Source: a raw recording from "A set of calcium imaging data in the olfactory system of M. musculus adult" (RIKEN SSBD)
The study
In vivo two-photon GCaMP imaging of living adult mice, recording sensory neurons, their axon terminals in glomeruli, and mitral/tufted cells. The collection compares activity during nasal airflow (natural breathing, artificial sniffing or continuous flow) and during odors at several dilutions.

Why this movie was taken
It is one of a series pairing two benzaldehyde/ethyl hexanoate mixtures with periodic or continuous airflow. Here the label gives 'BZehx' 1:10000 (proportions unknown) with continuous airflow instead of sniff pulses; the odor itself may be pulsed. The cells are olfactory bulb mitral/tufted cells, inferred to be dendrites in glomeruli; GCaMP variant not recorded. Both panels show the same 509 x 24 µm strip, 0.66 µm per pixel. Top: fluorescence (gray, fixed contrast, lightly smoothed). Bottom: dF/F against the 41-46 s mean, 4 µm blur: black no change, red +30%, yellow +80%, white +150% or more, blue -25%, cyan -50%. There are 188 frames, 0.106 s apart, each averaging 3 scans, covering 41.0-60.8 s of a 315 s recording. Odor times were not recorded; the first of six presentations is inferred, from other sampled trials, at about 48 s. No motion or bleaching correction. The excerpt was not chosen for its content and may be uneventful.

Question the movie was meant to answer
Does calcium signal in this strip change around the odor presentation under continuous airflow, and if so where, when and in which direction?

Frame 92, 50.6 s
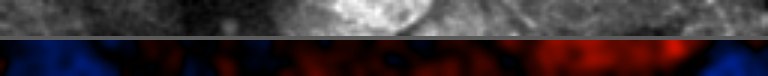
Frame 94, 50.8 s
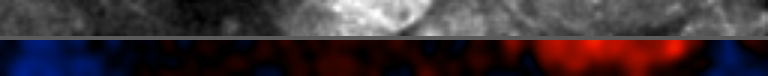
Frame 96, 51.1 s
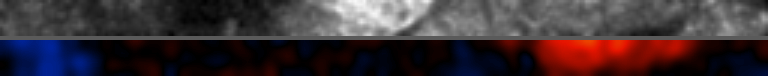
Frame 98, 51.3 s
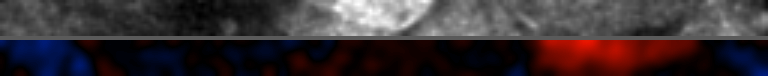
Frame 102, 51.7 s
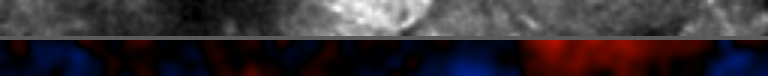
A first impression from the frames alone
One glomerulus changes from brief bursts to slow, sustained activity just as both end glomeruli fall below baseline. Seen: this neuropil fires briefly with both odor bursts, falls to or below baseline near 50.3-50.4 s, then climbs from 50.5 s to about +18% at 51.1 s. It is still about +10% at 51.7 s and near +5% at 52.2 s. The end domain reaches about -10% at 50.5 s and the far end is falling as it switches on. Known: periglomerular and other interneurons can delay or reverse mitral/tufted responses, and sensory input can be slow. Inference: this is a second response phase with its own drive, such as slow sensory input, recurrent dendritic excitation or release from inhibition. Disinhibition is weakly supported, because the end domain's partial recovery at 51.1 s did not reduce the activity. A three-part sequence of brief excitation, gap and seconds-long excitation next to suppressed glomeruli is not predicted by the background.

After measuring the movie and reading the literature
A smell-processing unit fires again after odor bursts
In a mouse's olfactory bulb, one odor-processing cluster (a glomerulus) gave two short bursts, returned to rest and then became active again for about a second or more; the late rise appeared in all four recordings opened, clearly in two and weakly in two, and why it happens is untested.

What cannot be tested comes first. Odor timing, the other five presentations and a calcium-insensitive reference are not in these files, so the cause of the response is open, and so is the question of whether it marks odor end or a long delay.

Mitral and tufted cells send dendrites into glomeruli, each serving one receptor type. In this strip several glomeruli fire two sharp bursts near 48.8 and 49.6 s and then decay. One of them, G, returns to or slightly below rest at 50.3-50.4 s and then rises again for more than a second. Decoded dF/F averages +19.0% over the 12 frames from 50.6 s, against at most +2.0% in windows without odor.

The late rise appears in 4 of 4 movies: +19.0, +11.8, +5.9 and +4.3%, each above every no-odor window of its own movie. It is weak in the two periodic-airflow movies. Correcting the region for their displacement changes nothing. The left end falls below its null range in 4 of 4, marginally in movie 3. The right end does so in only 2 of 4, so the title's 'both end glomeruli' does not generalise. In movie 3 most of the strip rises, so the event is not confined to G there.

Could processing have made it? Three-scan averaging and blur can soften timing but cannot create a rise after a return to baseline. Choosing the first presentation limits how general it is. Registration leaves G unchanged, though movie 4 drifts sideways by 0.3-0.6 px; focus and blood changes cannot be excluded.

Why does it happen? Disinhibition gains from the mirror-like left end in the continuous movies (r -0.84, -0.92) and loses from the periodic ones (-0.25, +0.07), and from movie 4, where a dip like that of movie 1 comes with a much smaller rise. Late sensory input is at least as plausible, since slow glutamate input is known to shape these cells. A separate set of dendrites is not supported: slow and burst maps differ more than the two bursts do in 2 of 4 movies and less in the other 2.

The reader overstated the surprise. Post-odor M/T glomerular responses inverted relative to the odor response are published (PMC13066794), and offset responses near glomeruli were proven by varying odor length (PMC3578271). What is left is the sequence of bursts, rest and slow rise in one glomerulus, which I did not see in the passages read. The source paper itself could not be read.

The deciding test is to lengthen the odor, average all six presentations, and image sensory terminals in G.

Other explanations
Mechanisms below can all sit under the best explanation and are not exclusive.
(1) Slow or late sensory-neuron input: about 0.3. For: a check reports slow, facilitating and biphasic glutamate input that M/T calcium follows. Against: input not imaged here.
(2) A different set of M/T dendrites in G: about 0.15. For: the slow map resembles the bursts less than the bursts resemble each other in _1 (0.62, 0.58 versus 0.81) and _4 (0.67, 0.78 versus 0.96). Against: the reverse in _3 (0.89, 0.74 versus 0.68) and _2 (0.87, 0.90 versus 0.69), so 2 of 4 each way; 3-5 frames per burst make these noisy.
(3) Release from lateral inhibition by the left end: about 0.15. For: mirror-like traces under continuous flow, r -0.84 and -0.92. Against: r -0.25 and +0.07 in the periodic movies; in _2 the left mean dip is larger (-13.7%) but the G rise smaller, and in _4 the dip (-8.8%) matches _1 (-9.5%) with a G rise four times smaller. Two slow traces recovering from the same bursts can correlate without a link.
(4) Rebound or recurrent excitation within G: about 0.2. For: the dip before the rise. Against: not tested.
(5) A third sniff or odor pulse: about 0.1. Against: bursts are about 0.7 s apart and sharp; this event is slow. The wider rise in _3 keeps it alive for that movie.
(6) Motion, focus, blood or scatter from neighbours: about 0.07. Against: registration leaves G unchanged, neighbours are falling in _1 and _2. For: lateral shift in _4 is -0.3 to -0.6 px in the slow phase (baseline sd 0.15), and no reference channel exists.
Airflow: larger under continuous flow in 2 versus 2 movies, but the periodic fields are displaced by 5-9 px, so plane and dose may differ.

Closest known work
Nearest: PMC13066794 (passages opened): two-photon imaging of M/T dendrites in glomeruli of Thy1-GCaMP6f mice; distinct glomerular groups respond during and after odor, and ON and OFF patterns are anticorrelated. Same: post-odor rise in one glomerulus while a strongly driven one falls below baseline. Different: 5 s odors there; here bursts, return to baseline and late rise occur in one glomerulus, resolved at about 0.1 s. Only that sequence is left as new, and only relative to the passages read.
PMC3578271 (passages opened): juxtaglomerular OFF cells, proven by varying odor length. Different: interneuron somata; that control is missing here.
PMC8059884 (passages opened): slow, facilitating, biphasic and prolonged glutamate input to M/T dendrites. Different: the two-burst, gap, slow sequence was not in the passages read.
PMC8578712 (passages opened): blocking multisynaptic excitation barely changes the timing of glutamate input, which favours sensory origin; suppressive M/T responses turned into slow rises under the blockers.
PMC3610170 (passages opened): offset 'responses' can come from sniff bursts in awake mice, a caution.
PMC6397952 (abstract only): M/T cells responding to concentration decrements.

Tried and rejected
Rejected as an explanation: lateral motion (registration leaves G unchanged), repeated frames, saturation, and misplaced regions in the shifted periodic movies (8 px correction).
Rejected from the first version of this report: that the rise is confined to G in general (false in _3); that tissue shift is always below 0.1 px (-0.3 to -0.6 px in _4); that the left dip is larger in _4 than in _1 on average (it is not); and that slow and burst maps reveal different dendritic weighting. The a check map correlations shared one baseline; with independent baselines and a burst-versus-burst control the evidence is 2 of 4 each way.
Rejected from the reader: 'both end glomeruli' as a rule (2 of 4).
Unusable: whole-strip registration during bursts in periodic movies (17-47 px). A check was a script error, redone as a check.

